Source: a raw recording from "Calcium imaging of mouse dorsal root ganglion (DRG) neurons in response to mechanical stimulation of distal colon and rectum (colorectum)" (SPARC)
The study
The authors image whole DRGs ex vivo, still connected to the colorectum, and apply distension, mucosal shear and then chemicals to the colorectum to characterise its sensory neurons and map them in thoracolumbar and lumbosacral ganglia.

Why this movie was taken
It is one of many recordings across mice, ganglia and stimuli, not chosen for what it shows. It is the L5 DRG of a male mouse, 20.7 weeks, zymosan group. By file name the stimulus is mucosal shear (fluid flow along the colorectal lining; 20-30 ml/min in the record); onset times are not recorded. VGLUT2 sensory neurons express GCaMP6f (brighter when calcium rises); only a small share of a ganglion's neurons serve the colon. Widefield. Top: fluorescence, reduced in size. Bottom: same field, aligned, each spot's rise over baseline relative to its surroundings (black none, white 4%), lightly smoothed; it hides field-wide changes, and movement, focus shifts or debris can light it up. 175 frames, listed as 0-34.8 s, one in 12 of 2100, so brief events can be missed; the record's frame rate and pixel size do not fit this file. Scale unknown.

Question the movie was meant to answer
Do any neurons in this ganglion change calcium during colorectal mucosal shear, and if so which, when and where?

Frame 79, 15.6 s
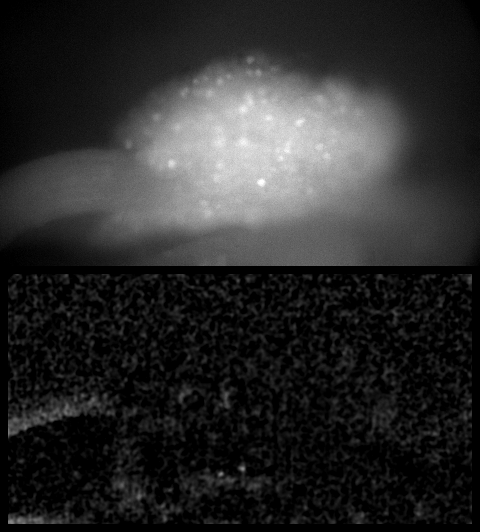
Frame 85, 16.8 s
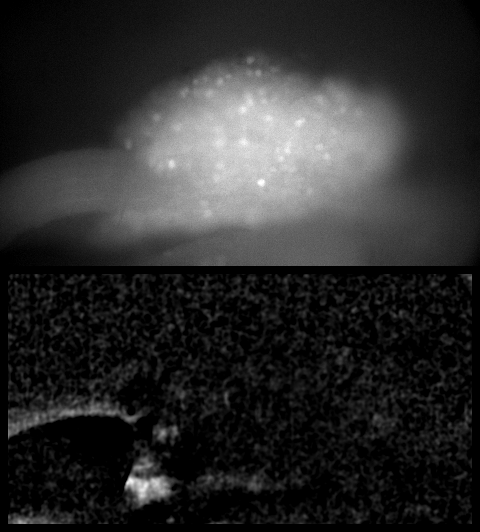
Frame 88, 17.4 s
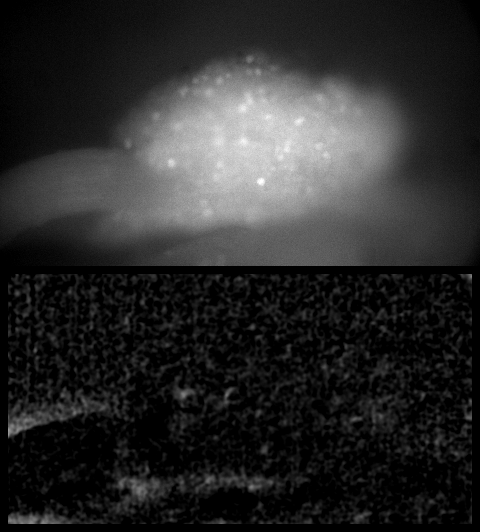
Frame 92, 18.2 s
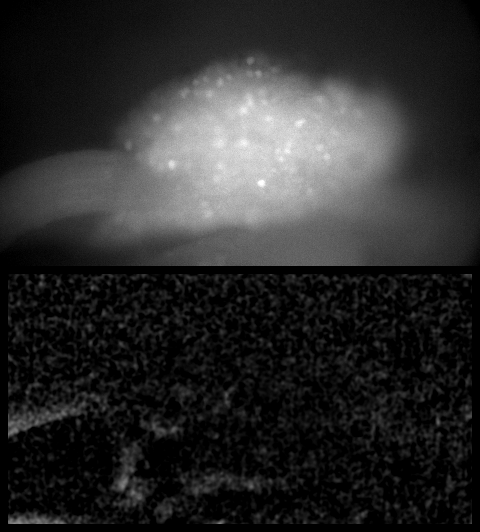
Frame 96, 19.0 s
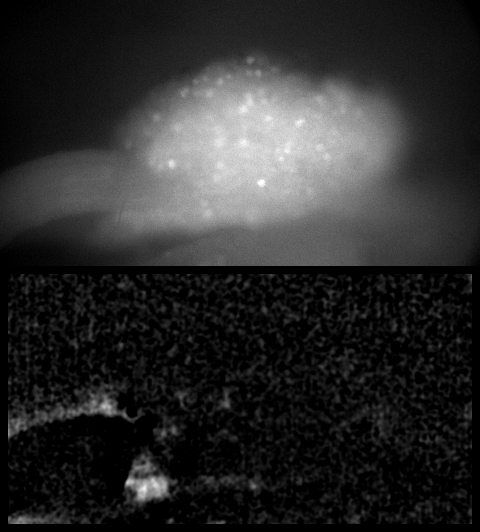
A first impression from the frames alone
Isolated two-peaked calcium transient during the likely flow period: the only candidate shear response. Seen: the site rises abruptly at 14.2 s to about 5% above its surroundings near 15.0 s, brightens again at 15.8-16.0 s and is gone by 16.6 s. It stays in place while the tissue is nearly still, and the rise is at least twice any other soma-sized one. Known: spike trains invading a DRG soma give fast rises and slower decays in GCaMP6f, and few L5 neurons serve the colon. Inference: two short spike bursts in one small or partly buried neuron. It could be a rare colonic afferent, but one event without a recorded onset cannot separate shear from spontaneous or non-colonic input.

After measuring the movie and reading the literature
Brief nerve-cell flash, not clearly caused by flow
One small spot in one mouse sensory ganglion brightened by about 5% for about two seconds, probably because one nerve cell fired a few times, but it happened once in one movie and nothing shows that fluid flowing through the gut caused it.

No test available here can show that flow caused this flash: pump onset is unrecorded, there is no shear repeat at the same depth, and no recording without stimulus. What follows concerns 1 event at 1 site in 1 movie.

The flash itself is seen. A spot about 5 px across, smaller than resting neighbours (7-12 px), jumps from 0.7% to 2.7% above its surroundings at frame 72 (14.2 s), peaks at 5.3% at frame 76 and is nearly gone at frame 84. It is present in single top-panel frames without my alignment or averaging, so neither the display nor registration made it. The spot stays within 1 px. At 372 other positions the largest mean rise in the same frames is 0.60%, against 3.16% here.

Two parts of the first description weaken. The second peak is probable, not proven: a single hump is rejected at p = 0.025 with the lowest noise estimate but not with slightly higher ones. And the event is not twice any other soma-sized rise: a neighbour reaches 4.1%, and brightens again during the possible second peak. A bright soma scores equally in another detector, probably because its clipped pixels came off the ceiling when the field dimmed.

A few spikes in one small or partly buried neuron is the best reading, inferred from shape: the same laboratory reports single-spike transients above 3% and about 1.3 s wide. A particle that stuck briefly remains possible, because the tissue hardly moved during the event.

The cause is untested. The event lies within the period of tissue displacement (about frames 25-134), but starts at no movement step. The neighbour was active before the first movement, so activity without an evident stimulus exists here; yet such early activity was clear in only 2 of 6 movies, and the candidate was quiet then, which keeps shear open. The site is silent in distension at the same plane, where two other cells are detected. That suits a mucosal afferent, but equally a cell that seldom fires.

The nearest paper, PMC7991386, already describes low-rate shear-evoked spikes in colorectal neurons. The group's earlier survey found 7 of 791 colorectal neurons in L5, none of them mucosal. What is left as new is one unexplained event. I put a neuronal transient at about 90% and a shear response at about 20%. The valve log, all 2100 frames and same-depth shear and no-flow repeats would decide.

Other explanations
Shear-evoked spikes in a colonic afferent (about 20%). For: falls between first displacement (about frame 25) and its return (134), a window similar to the Lyr2 shear movie; silent in same-plane distension, as a mucosal afferent would be; the source paper says shear evokes low-rate spikes. Against: 1 event, no time lock, 0 repeats, prior L5 scarcity. Displacement is only a stand-in for flow.
Particle that stuck briefly (about 6%). For: no clear resting soma (contrast about 1%), smaller than neighbours; the tissue was still during the event, so I could not test whether the spot moves with the tissue. Against: fixed within 1 px for 12 frames, appears and vanishes in place, graded intensity.
Dust, registration, focus or saturation (about 2%). Against: present unaligned, compact, annulus flat, grey level below ceiling. A saturation artefact probably does explain another soma here.
Satellite glia or subcellular calcium (about 2%). Not tested; abrupt onset argues against it.

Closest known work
PMC7991386 (opened), nearest: same lab, preparation, indicator and stimulus; shear evokes single-spike transients. Differs: no single-event or spontaneous analysis seen; L5 pooled with L6 and S1 in the text.
PMC6513768 (opened): same lab; 7 of 791 colorectal neurons in L5, all high-threshold muscular, so no shear-only L5 neuron there. No zymosan group in the passages read.
PMC11017743 (opened): spontaneous transients in mouse L4 DRG in inflammatory pain, silenced by nerve lidocaine. Differs: in vivo, GCaMP6s, hindpaw or joint.
PMC11024818 (abstract only): satellite glial calcium signals; glial rival only.
Left as new: only this single event at this site.

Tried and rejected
Motion, focus and alignment as cause of the onset: rejected. Noise: rejected by a 372-position null in the same frames. Look-elsewhere over whole tissue and several windows: many detections above 1.2% sit at window edges or follow movement, so I do not use them as a cell count; the largest rival was checked and is probably clipping. Single-hump bootstrap: went partly against the two-peak claim. Repeat at the site: none. Displacement as timing: distension steps of about 24 frames against the stated 5 s support 0.2 s per frame (plot), but give no valve times here. L6 shear sites share no latency and one ramps before displacement. Device-protocol search: nothing useful.

